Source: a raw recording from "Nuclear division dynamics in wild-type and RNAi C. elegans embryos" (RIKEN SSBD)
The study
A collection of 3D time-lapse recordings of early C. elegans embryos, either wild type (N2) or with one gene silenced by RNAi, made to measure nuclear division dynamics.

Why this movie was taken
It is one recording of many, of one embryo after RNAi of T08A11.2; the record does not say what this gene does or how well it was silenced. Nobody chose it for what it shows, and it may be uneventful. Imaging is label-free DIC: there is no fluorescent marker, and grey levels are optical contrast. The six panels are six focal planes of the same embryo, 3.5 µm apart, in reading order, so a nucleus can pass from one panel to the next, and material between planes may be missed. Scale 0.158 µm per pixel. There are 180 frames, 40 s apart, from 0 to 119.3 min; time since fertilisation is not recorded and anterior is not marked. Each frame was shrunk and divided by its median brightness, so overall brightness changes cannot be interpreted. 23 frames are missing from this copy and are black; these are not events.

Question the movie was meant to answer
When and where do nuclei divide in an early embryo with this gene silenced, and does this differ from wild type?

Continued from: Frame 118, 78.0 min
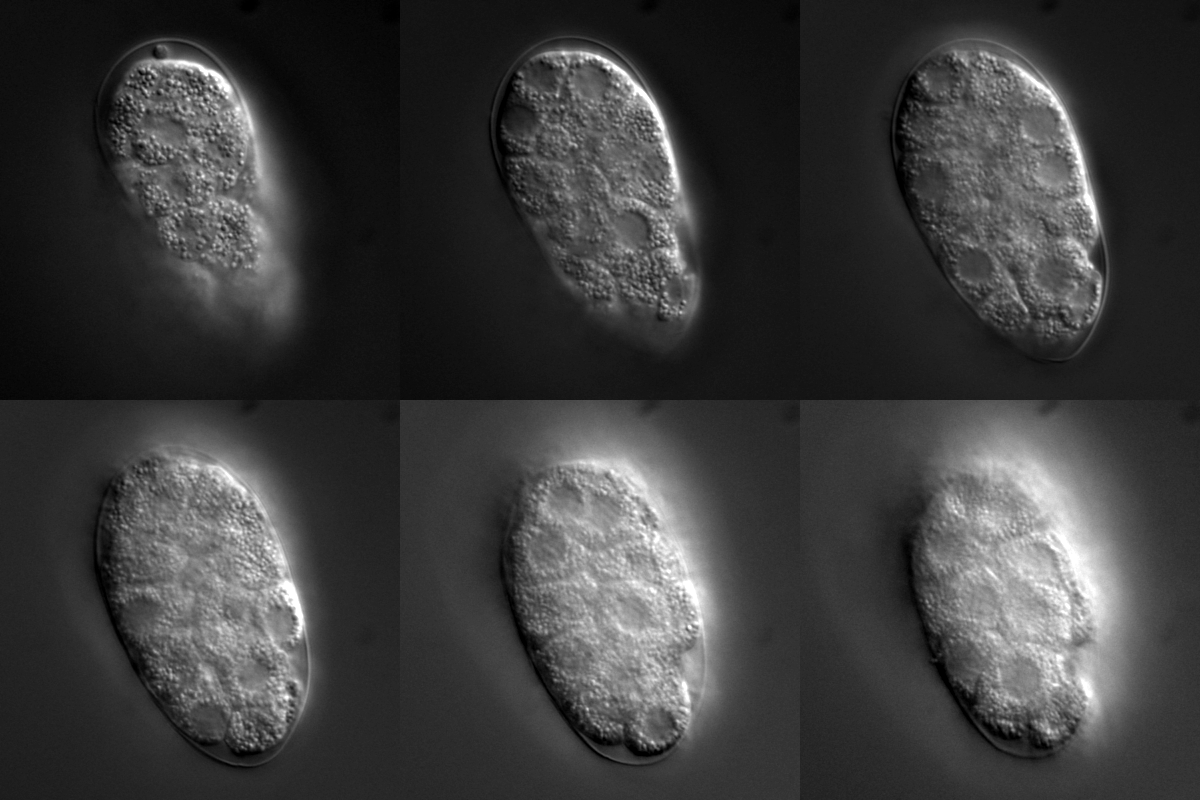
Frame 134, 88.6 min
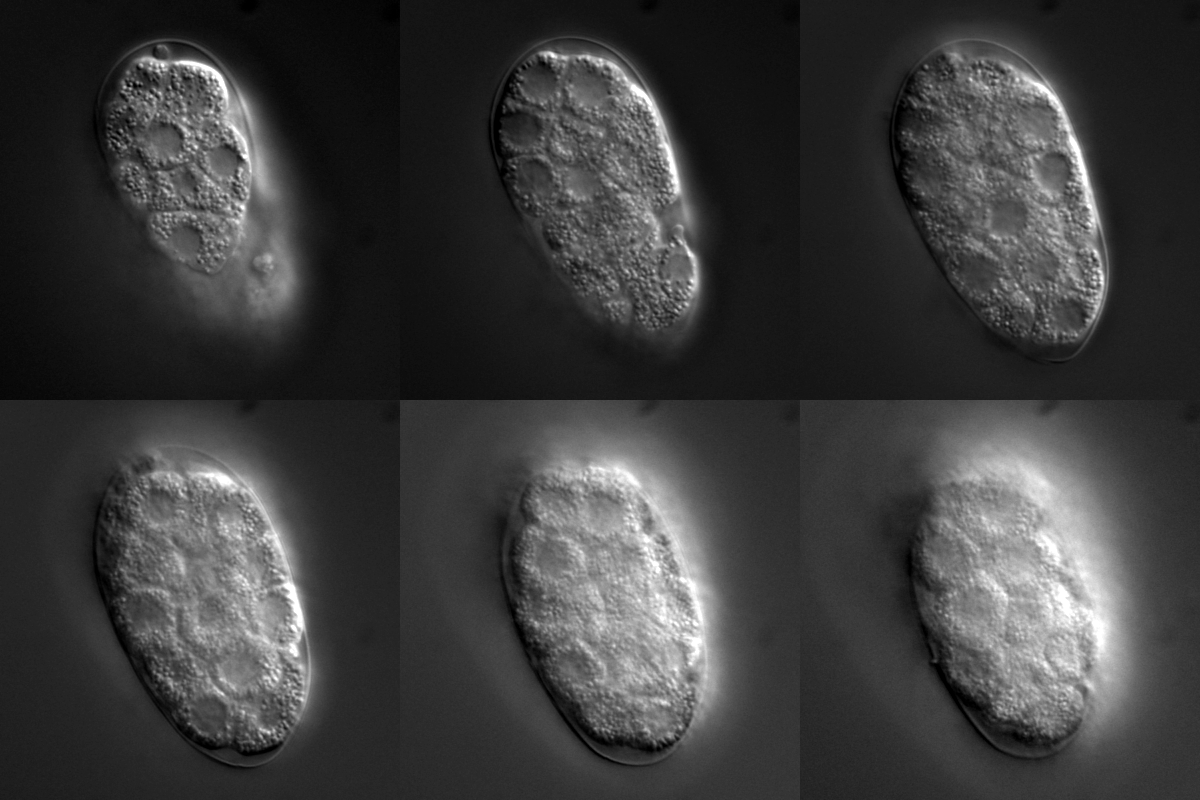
The embryo is gastrulating: the two gut precursors, Ea and Ep, sink from the ventral surface while still in interphase. Both descend from the cell that formed next to P2's daughters, so their E identity now rests on position and timing together. Ea's large bordered nucleus passes from the second plane at about 79 min to the third by about 83 min, shifting toward the embryo's centre, and Ep's passes from the third plane to the fourth by about 87–90 min. Anterior nuclei in the second plane stay put, arguing against focus drift or a whole-embryo roll. In wild type, myosin enriched at the apical cortex constricts the exposed faces of Ea and Ep (PMC10081768), and neighbours extend over them (PMC3583717). A shallow posterior cell with its own nucleus, probably an MS descendant, lies over the vacated region, fitting such cover.

Bordered nuclei return in the MS granddaughters from 80 min. In the deepest plane two or three rounded cells lose their crisp nuclei at about 82–84 min, probably C's daughters dividing, some 23 minutes after C. The shallow anterior AB nuclei stay in interphase. The presumed P4 keeps its nucleus on the posterior flank, undivided. No clear RNAi defect is evident.

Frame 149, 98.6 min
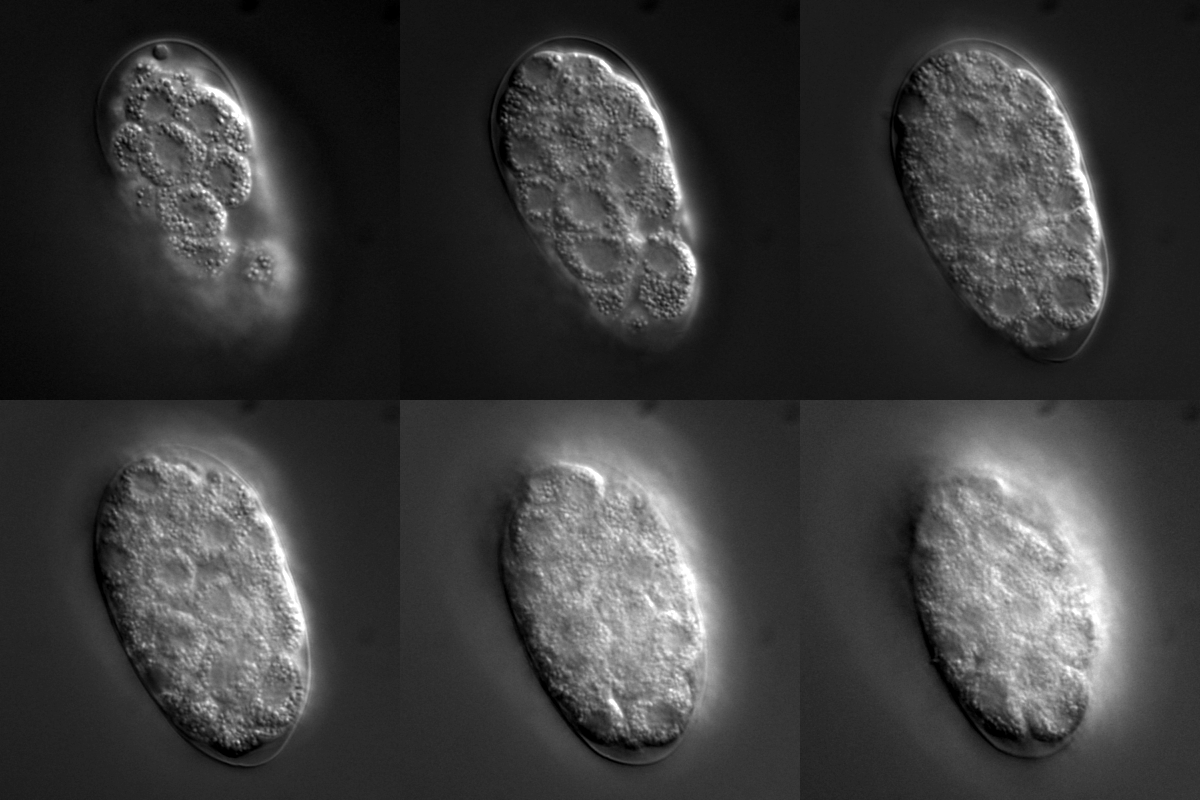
Most of the AB lineage goes through another mitosis, so the anterior fills with smaller cells. At 88.6 min large bordered nuclei still lie in its middle and fifth planes; by 90.6 min many lose their outlines and notches appear at the anterior surface. Rounded lobes follow by 92.0 min, fitting envelope breakdown, cortical rounding and cytokinesis. Small nuclei return in some shallow cells by 97.3–98.6 min. About 25 minutes separate this AB round from the last, against roughly 17 before; wild-type embryos recorded the same way lengthen from about 18 to 25–28 minutes, so this slowing is normal.

The MS granddaughters' nuclei keep their borders throughout, on their own slower clock. The shallow cell over the vacated region loses its clear nucleus from the top plane by 95.3 min, and a large bordered nucleus then lies one plane deeper, so it has probably sunk a little, although division is not excluded.

Ea and Ep stay inside. Ea's nucleus, in the third plane until about 94 min, loses its border by 96–97 min, and Ep's, in the fourth, softens by 98.6 min. That is about 40 minutes after E divided, so the gut precursors are probably entering mitosis internally; cleavage is not visible. No clear RNAi defect is evident.

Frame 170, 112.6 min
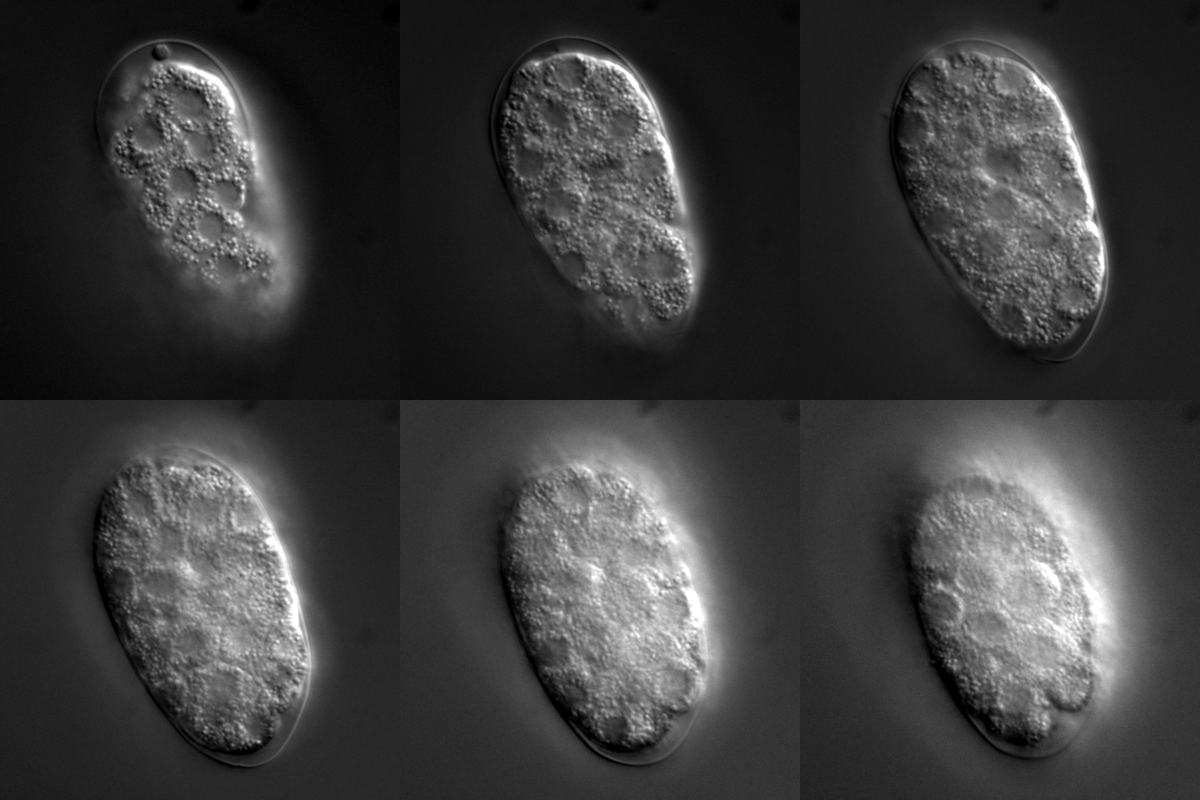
The MS-derived cells probably divide while most AB-derived cells return to interphase. In the shallowest planes, the large bordered central nuclei persist to about 101 min, fade around 103–105 min, and give way by 112.6 min to more closely spaced, smaller nuclei. This comes about 30 minutes after the central mitosis near 74 min, so these cells' cycle has lengthened too, as in wild type, although I cannot pair daughters and some nuclei may have moved in from other planes.

AB nuclei reappear from about 103 min in the deep planes and grow into bordered areas by 110–112 min, fitting envelope rebuilding and nuclear import. The shallow cells lose their beaded, rounded outline as cortices relax and contacts spread.

Of the two large posterior nuclei in the second plane, the one in the cell over the ingression site disappears by about 105 min, in step with the MS divisions; the presumed P4's stays large and bordered, as a slow germline cell should. Ea and Ep lose their last clear outlines by about 100 min, and from about 106 min a rounded, outlined internal cell with a growing nucleus appears in the fourth plane, perhaps an E daughter. A few deep flank cells look rounded, without clear cleavage. No clear RNAi defect is evident.

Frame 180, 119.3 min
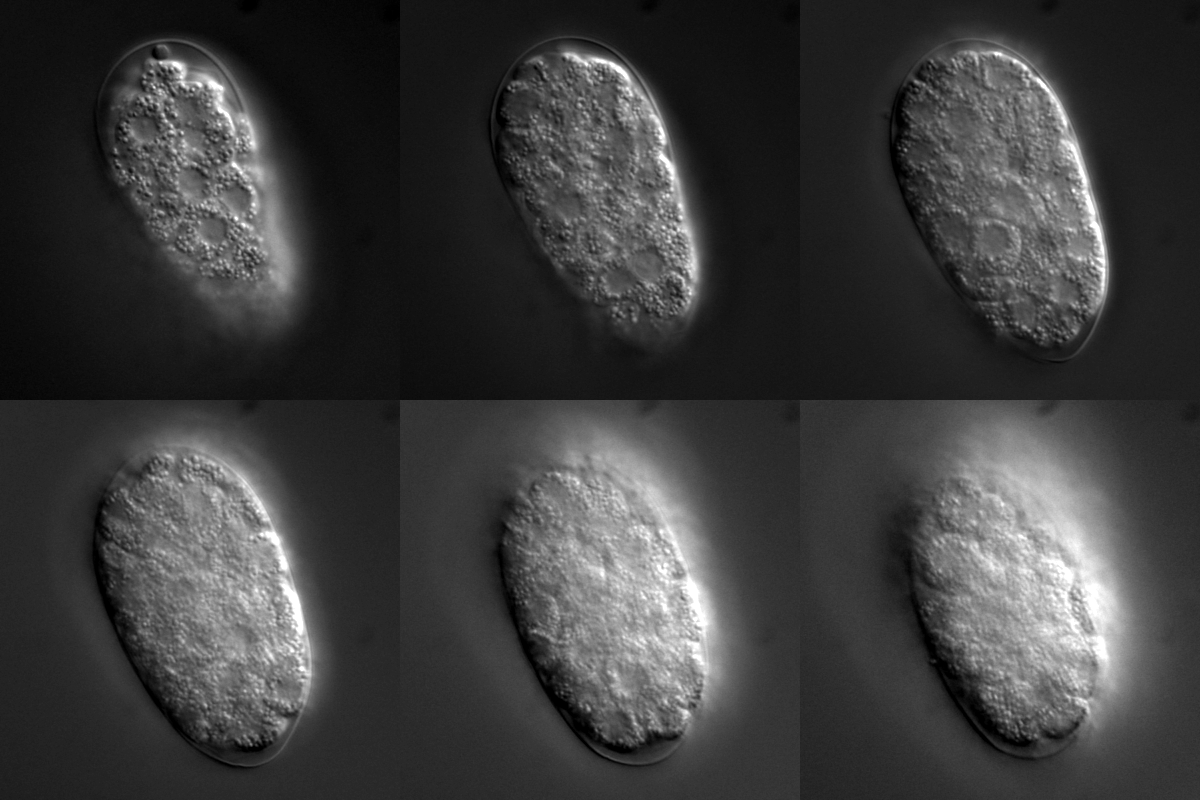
The AB lineage has probably entered another wave of mitosis, while the presumptive MS-derived cells stay in interphase. At 112.6 min bordered nuclei still lie in the deep planes; from about 114 min they fade, and by 116–119.3 min granules fill most of those areas. The anterior nuclei in the second plane also lose definition, and rounded lobes reappear at the anterior surface, fitting envelope breakdown and cortical stiffening. Shallow nuclei stay sharp, which argues against focus drift. About 25 minutes separate this wave from the last; completed cleavages and re-formed daughter nuclei are not yet evident.

The central shallow nuclei look larger and crisper, as expected some 15 minutes after their presumed division. Farther posterior, an internal cell in the third plane gains a large nucleus from about 113 min, sharply outlined by 115 min. It may be an ingressed E descendant, but I cannot trace it.

The recording ends with lineage-specific clocks still running and no clear RNAi defect; one embryo without measured silencing cannot exclude a subtle one.

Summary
Maternal PAR polarity and local cell-cycle control turn one zygote into unequal cells that divide on separate clocks, while the eggshell confines their packing. The zygote divided at about 5 min into a larger AB and a smaller P1. AB entered anaphase at about 19.3 min and P1 at about 21.3 min, giving four cells. The AB daughters divided at about 33 min, probably along the viewing axis, then EMS at 38 min and P2 at about 41 min, making eight cells.

Between 43 and 49 min the embryo rolled inside its shell, turning its ventral side toward the shallow planes. Further AB mitoses came at about 49–54, 64–67 and 89–92 min, with another probably starting at 114–119 min. Other lineages followed their own clocks: MS at about 54 min, E at 57, C at 60, P3 at 65–67 and the MS daughters at 73–76. From about 79 min the gut precursors Ea and Ep sank inward, beginning gastrulation, and they probably divided inside at 96–100 min.

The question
Largely answered. Divisions and positions are clear through eight cells, and the founder lineages can be followed to gastrulation, though many later AB daughters cannot. Wild-type embryos recorded the same way show AB, P1, EMS and P2 dividing within about a minute of these times. Their later AB waves centre on 47–49, 65–67 and 91–95 min, against 50, 67 and 92 here. A second T08A11.2 RNAi embryo gives 49, 66 and 93.

I saw no clear difference from wild type. Silencing was not measured, few embryos were compared, and 40 s sampling would miss small timing or spindle-position changes. "No visible defect" therefore does not mean the gene is dispensable.

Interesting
Timing identifies the cells as well as position does. The central shallow cell that divided about four minutes after the AB wave is MS: it can be followed from the EMS division through the roll, and its daughters also skip AB waves. The identity is fairly sure. Histone–GFP lineage tracing with an MS reporter would confirm it.

AB cycles lengthen after the 64–67 min wave, from about 17 to 25 min. Wild-type embryos do the same (18 to 25–28 min), so this is development, not the RNAi. Falling cell size may contribute: cycle duration correlates negatively with cell volume in these lineages (PMC4309120). A PCNA reporter in embryos of different sizes would test this.

Gastrulation starts on schedule despite the RNAi. From memory, T08A11.2 encodes the splicing factor SFTB-1 (to be checked). Embryos depleted of sftb-1 transcripts are reported not viable (PMC6830814), yet Ea and Ep ingressed here. Either silencing was weak or the defect comes later; I cannot tell which. Measured knockdown, an end-3 reporter and longer recordings would decide.

